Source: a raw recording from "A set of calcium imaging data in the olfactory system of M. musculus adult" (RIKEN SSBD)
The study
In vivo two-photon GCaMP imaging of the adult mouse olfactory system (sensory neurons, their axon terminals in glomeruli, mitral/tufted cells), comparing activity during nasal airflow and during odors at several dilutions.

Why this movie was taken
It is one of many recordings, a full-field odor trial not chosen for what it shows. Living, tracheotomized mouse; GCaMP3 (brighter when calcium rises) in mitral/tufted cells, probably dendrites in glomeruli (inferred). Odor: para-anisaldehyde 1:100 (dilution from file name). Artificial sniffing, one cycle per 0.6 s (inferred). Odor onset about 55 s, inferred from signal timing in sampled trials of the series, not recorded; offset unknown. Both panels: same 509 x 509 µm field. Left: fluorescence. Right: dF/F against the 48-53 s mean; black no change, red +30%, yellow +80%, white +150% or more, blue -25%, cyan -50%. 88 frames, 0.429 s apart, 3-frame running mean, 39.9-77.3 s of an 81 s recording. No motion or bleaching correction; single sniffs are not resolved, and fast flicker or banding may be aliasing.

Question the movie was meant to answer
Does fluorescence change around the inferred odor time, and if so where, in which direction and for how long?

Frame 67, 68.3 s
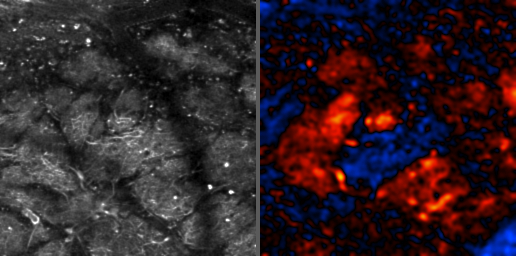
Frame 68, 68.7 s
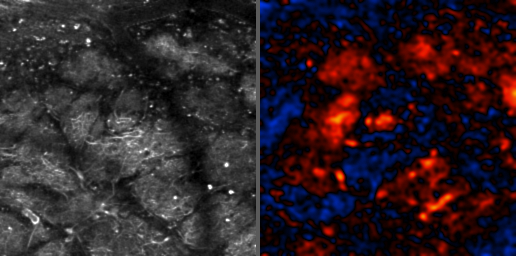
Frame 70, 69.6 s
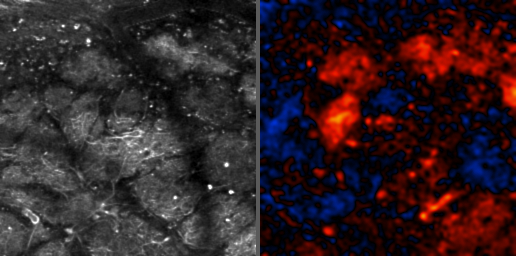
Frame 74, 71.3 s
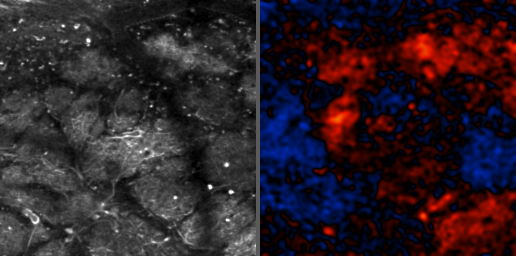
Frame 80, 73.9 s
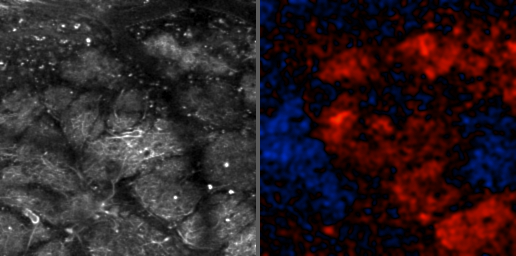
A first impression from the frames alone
A possible off-responding glomerulus that the notes do not single out. Seen: this territory is weak or near reference late in odor (65.3-67.8 s), then is clearly raised as a filled outline by 68.3 s, while most excited glomeruli collapse. It stays raised through about 73.9 s, weakens by 76.0 s and is nearly gone by 77.3 s. Inference: rebound after inhibition, returning airflow drive or a true offset response. Its contained outline argues against a diffuse focus or background change.

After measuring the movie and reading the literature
One glomerulus brightens when the odor ends
In three of three repeats in one mouse, a dim glomerulus that is at most weakly active during a roughly 12-second odor brightens when its strongly driven neighbors switch off, then fades over several seconds; this resembles a known, uncommon response type.

Two limits come first. Odor duration was constant and stimulus times are inferred, so a response to true odor offset is not proven. Sensory terminals were not imaged and inhibition was not manipulated, so the mechanism is untested.

What is seen is solid for this one glomerulus in one field. It is a dim, rounded territory about 96 by 52 um across. In 3 of 3 trials its raw signal is 10-17% above baseline late in odor and 22-30% just after about 68 s. The step, 0.14-0.17, is about four times the largest sham change in its own baseline. It is five to seven times smaller in the surrounding ring, survives every level of surround subtraction tried, and is absent from three controls in the same scan rows. Position and bright landmarks do not jump. The three-frame averaging blurs timing but cannot create a rise lasting seconds.

The first reader's details need correcting. The raw trace is not at reference late in odor, the rise has only begun at 68.3 s, and signal remains 13-18% above baseline over 75-77.4 s. How much of the odor-period signal belongs to this glomerulus is unsettled: it falls from about 0.07 with full ring subtraction to 0.01-0.03 with a stronger one. A weak on phase plus an off phase, or an off response alone, both fit.

Strongly driven glomeruli half-fall at 67.6-67.9 s; the target half-rises at 68.4-68.6 s. Of ten territories placed by eye, four rise above their pre-odor level, two recover from suppression and four fall. I infer release from inhibition. Against it, the raw mean never drops below baseline, dips at onset appear only after subtraction, and a moderately driven lower-right glomerulus falls rather than rises. Loss and return of airflow drive is weakly supported, since sniff-related ripple was not lost in odor. Excitation by falling odor concentration and an off response in sensory neurons stay possible.

The class is known. In mitral/tufted glomeruli of anesthetized mice, 28 of 500 measurements had on and off responses and 2 of 500 an off response, dynamics not seen in sensory input (PMC8474650). OFF responses elsewhere in the glomerular layer follow odor end when duration is varied (PMC3578271). What remains here is another example, with a longer odor and a slow decay. The likely source paper was unavailable, so whether it plots this is unknown.

Verdict: a real, repeatable example of a known, uncommon response; mechanism open.

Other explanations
1. Falling or residual odor exciting a glomerulus with a non-monotonic concentration response. For: decay over several seconds; the neighbor peaks at both onset and offset. Against: no clear target peak at onset. About 0.2.
2. Return of airflow-locked drive. For: pre-odor sniff-alias ripple (0.016-0.019) exceeds that of a nearby control (0.002-0.007); after odor it is 0.029-0.035. Against: during odor it is already 0.030-0.033, so it was not lost; post-odor level lies 0.2-0.3 above pre-odor. Ripple is strongly attenuated by the 3-frame mean. About 0.1.
3. Off response inherited from sensory neurons. Not testable here; PMC8474650 reports such complex dynamics in output, not input, glomeruli. About 0.15.
4. Optical or processing artefact (scattered light, motion, bleaching, row banding, display). Against: ring, same-row controls, landmarks, three repeats. At most 0.05 for the step; scattered light may explain much or all of the odor-period rise.
5. Fixed delay from onset. Cannot be excluded because duration was constant; thought unlikely because it coincides with the collapse of other glomeruli.

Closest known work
Nearest: PMC8474650 (opened, passages read): two-photon mitral/tufted glomeruli, anesthetized mice; 28/500 measurements had on and off responses, 2/500 an off response; such complex dynamics were not seen in sensory input. Same compartment and class. Differs: repeated 3-s odor pulses, other odors and indicators, no artificial sniffing. Left as new here: only another example, with a longer odor and decay over several seconds.
PMC3578271 (opened): OFF responses in juxtaglomerular cells (3%) and 2% of 91 responding glomerular regions; varied duration showed offset locking; 4/7 inhibited cells rebounded above prestimulus level. Differs: bulk-loaded dye, mixed cell types.
PMC6397952 (opened): mitral/tufted units selective for concentration decrements. Differs: spikes, concentration steps.
PMC3610170 (opened): apparent offset responses in awake mice from sniff bursts. Differs: sniffing here is artificial (inferred).
PMC11908152 (opened; no offset passage returned): non-monotonic concentration responses in mitral/tufted glomeruli; relevant to rival 1.
PMC8059884 (opened): glutamate input with prolonged increases returning slowly after offset; relevant to the slow tail.
PMC7335155 (opened): sensory neuron antagonism; nothing on offset in passages returned.

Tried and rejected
Motion/focus: no jump at the step. Scattered light as cause of the step: ring subtraction 0.5-1.6 leaves it. Row banding: same-row controls do not rise. Chance: sham steps. Loss and return of sniff ripple: not seen in the target, though the same measure sees it in the central glomerulus (0.036-0.040, 0.014-0.018, 0.036-0.041). Net inhibition: absent in the raw mean, found by the same measure in the center (-0.24 to -0.25) and lower-right corner (-0.32 to -0.43). Uniqueness: rejected. Not settled: pure off versus weak on plus off. My first draft said a weak on component survives correction in all trials; it does at factors up to 1.3 for the whole odor period, but shrinks to 0.01-0.03 at 1.6. Averaging: the 3-frame mean blurs timing by about 0.4 s each way but cannot make a step lasting seconds; a mean over the outline could hide mixed excited and inhibited dendrites.

